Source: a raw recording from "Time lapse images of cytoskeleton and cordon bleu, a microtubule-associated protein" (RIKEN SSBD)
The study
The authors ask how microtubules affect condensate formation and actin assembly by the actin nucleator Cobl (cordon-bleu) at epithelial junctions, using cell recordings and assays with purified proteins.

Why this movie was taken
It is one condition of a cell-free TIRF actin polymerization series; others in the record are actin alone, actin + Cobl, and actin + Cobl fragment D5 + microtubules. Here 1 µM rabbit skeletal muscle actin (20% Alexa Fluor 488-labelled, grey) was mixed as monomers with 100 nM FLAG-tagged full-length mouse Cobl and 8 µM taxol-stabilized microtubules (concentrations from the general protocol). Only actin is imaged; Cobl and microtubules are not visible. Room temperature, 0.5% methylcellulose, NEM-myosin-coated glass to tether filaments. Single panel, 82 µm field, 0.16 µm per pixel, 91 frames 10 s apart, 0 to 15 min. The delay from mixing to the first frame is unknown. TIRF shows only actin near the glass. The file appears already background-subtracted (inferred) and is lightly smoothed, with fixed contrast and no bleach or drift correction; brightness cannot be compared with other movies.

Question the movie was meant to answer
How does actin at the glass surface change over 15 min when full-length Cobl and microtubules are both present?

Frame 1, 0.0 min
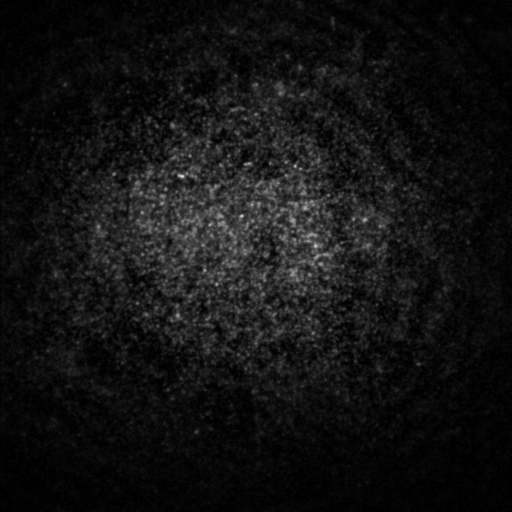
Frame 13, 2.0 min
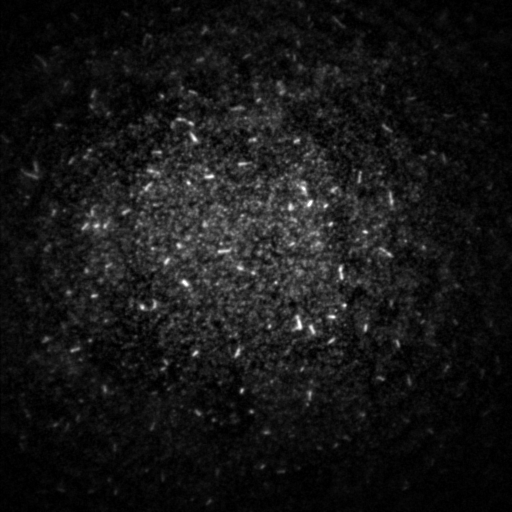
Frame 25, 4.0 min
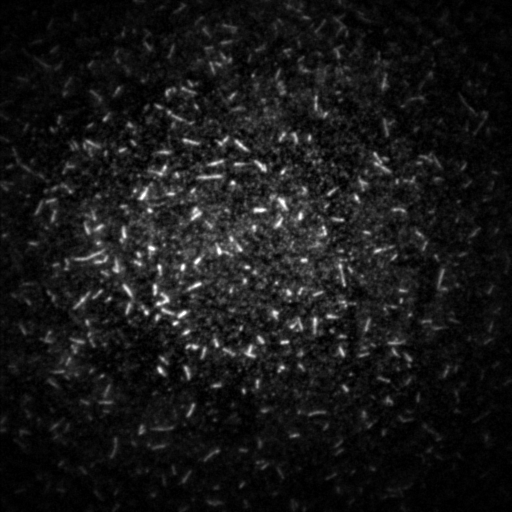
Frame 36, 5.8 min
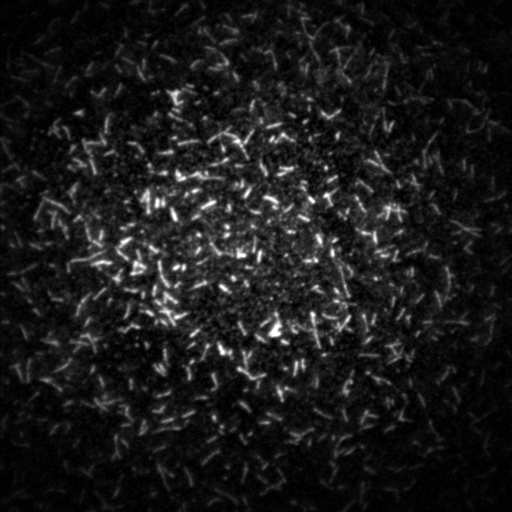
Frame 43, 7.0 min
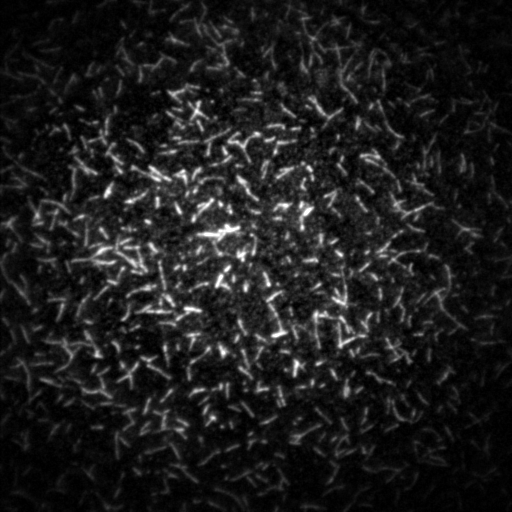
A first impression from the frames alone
Very early supply of many uniformly short filaments, instead of few filaments that lengthen. Seen: actin goes from a few short rods at 0 min to roughly a hundred filaments by 2 min and more than 250 by 4 min, while most stay about 1–3 µm. By the notes, sister recordings without this combination show at most a few filaments at 2 min. Cobl alone reaches a similar number only at 15 min, with about twice the total filament length seen here at 5.8 min, so a simple time shift does not explain the difference. Established: more nuclei sharing the same monomer give more and shorter filaments, and a WH2 fragment of human Cobl severs filaments in vitro. Inference: microtubules may switch full-length Cobl into a high-nucleation or nucleation-plus-severing mode. Filaments that only grew in solution before landing should arrive longer each minute, so a landing length that stays short would favour continued nucleation or severing.

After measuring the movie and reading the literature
Cobl plus microtubules: early, numerous, short actin filaments
In the one recording made with the actin-building protein Cobl and microtubules, many very short actin filaments reached the glass within two minutes, earlier than in four comparison recordings, but the filaments also clung to the glass better in this recording, so how much of the excess is new filament formation is unsettled.

The tests that would settle the cause cannot be run: there is no actin-plus-microtubule control, no replicate and no bulk assay. What follows is one movie against four.

The observation stands. With full-length Cobl and microtubules, short actin rods settle on the glass almost at once: 99 at 2 min and 213 at 4 min, against 10 and 21 for Cobl alone, 13 and 50 for the D5 fragment with microtubules, and 20 or fewer for actin alone. Their measured median of 1.6 µm at 2 min is inflated by about 0.6-0.8 µm.

Short length is not just youth. When each movie first holds about 95 filaments, the median is 1.6 µm here, 2.6 µm with Cobl alone and 2.4 µm with D5 plus microtubules. Added noise does not shorten the sister movies' filaments. A longer mixing delay alone would lengthen filaments, not shorten them.

Most filaments arrive already formed. Arrival length creeps from 1.46 to 1.83 µm over the movie's first eight minutes, but stays below Cobl alone at the same time (1.67 vs 2.41 µm at 5-6 min). That fits many nuclei sharing monomer, or capture of shorter filaments. It does not single out severing: none of the eight break candidates viewed convinced, although five were not viewed and the search had no positive control.

Retention is the main evidence against a pure nucleation reading. A 2-3 µm filament is still in place after 30 s in 74% of cases here, 30% with Cobl alone, 44% with D5 plus microtubules and 59% in actin alone. I therefore counted brief visitors, which need not stick. Before 3 min they are 5-10 times more frequent than with Cobl alone, and later they are still shorter (1.67 vs 2.31 µm). But they are only about three times more frequent than with D5 plus microtubules, and by 5-6 min there are fewer than in either. The total arrival excess also shrinks, from 6-9-fold over Cobl alone to about 2-fold after 4 min. In the D5 movie, better-retaining sectors hold more filaments; in this movie they do not.

Extra early nucleation is my leading explanation, at about 50%; surface capture has about 35% and probably contributes in either case. Two actin-alone repeats differ three-fold in final count, so field-to-field spread is large.

The source paper could not be opened. Its record shows that this comparison was the movie's purpose, so the boost is probably reported. The nearest paper opened, PMC4559358, covers Cobl nucleation without microtubules. More, shorter filaments are what a stronger nucleator should give, so interest is low to moderate.

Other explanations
1. Stickier surface or capture of shorter filaments (denser NEM-myosin, or Cobl/MT bridges). About 35% as main cause, very likely a contributor.
FOR: chance-corrected 30 s survival of 1.2-2.0 µm objects is 0.59 in main (frames 8-20) vs 0.30 Cobl alone, 0.38 D5+MT, 0.46 ctrl1; for 2.0-3.2 µm, 0.74 vs 0.30, 0.44, 0.59. Stayers divided by stayers plus visitors at 1-4 min is about 0.3-0.4 in main vs about 0.1-0.2 or less in Cobl alone and D5+MT. D5+MT sectors: retention and count correlate (rho 0.90).
AGAINST: ctrl1 retains well but has few filaments; brief visitors are also more frequent early and shorter. Capture rate itself cannot be separated from supply.

2. Severing. About 5%.
FOR: arrival length rises slowly; PMC4559358 cites severing by a WH2 fragment of human Cobl.
AGAINST: 13 automatic break candidates in main (1.43 per 100 µm·min) vs 7 in Cobl alone (1.03) and 2 in ctrl2 (1.48); 0 of the 8 main candidates viewed was a convincing break, 5 were not viewed. The detector was not proved on a known break, so this null is weak. Severing in solution is invisible.

3. Different delay, temperature or seeds in the stock. About 10%.
FOR: delay unknown, n=1. AGAINST: delay alone lengthens filaments; seeds should arrive at once and then fall off, but arrivals rise for 7 min.

4. Detection, contrast or processing artefact: under 3% for early count and length. Late values are affected by crossings.

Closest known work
Nearest paper opened: PMC4559358 (passages read). Same: Cobl nucleates actin through its three WH2 domains; it cites severing by a C-terminal human Cobl fragment. Different: regulator is Ca2+/calmodulin, no microtubules, and it says full-length Cobl could not be purified. Left as new relative to it: early, short, well-retained filaments with full-length Cobl plus microtubules, in one movie.

Source paper 10.1126/sciadv.adf6358: not opened (unavailable); presumably reports the assembly boost, so novelty over it is unknown.

Not opened, abstract openings only: PMC6838200, yeast Aip5 condensates promote actin assembly with formin Bni1, no microtubules; PMC3095617, ectopic actin nucleation on microtubules in cells, not shown to involve Cobl.

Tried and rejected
- Severing search: 0 of 8 viewed main candidates convinced; 5 of 13 not viewed; no positive control.
- Elongation of tracked filaments as a depletion test: medians mostly 0-0.3 µm/min, wide spread, not discriminating.
- Lower thresholds: 20-61 false objects per field in frame 1, so not used.
- Poor signal as cause of shortness: rejected. Noise added to the sister movies left medians at 2.1-2.7 µm; 0.5 µm synthetic rods were found 42 of 64 times at main's signal level.
- Local patch: rejected, quadrants equal.
- Duplicate frames: none; saturation at most about 0.1% in main.
- Pure time shift: does not fit these five movies, since length differs at matched count.
- Retention as the whole story: not rejected outright. Visitors argue against it before 3 min, weakly against D5+MT.
- Raw data could not be checked: the file is 8-bit, background-subtracted and smoothed. Fixed contrast within the movie and the noise tests make it unlikely that this created the early rods. Nothing is projected or averaged in time as far as the record says, but TIRF shows only the glass surface, so surface numbers are not solution numbers.

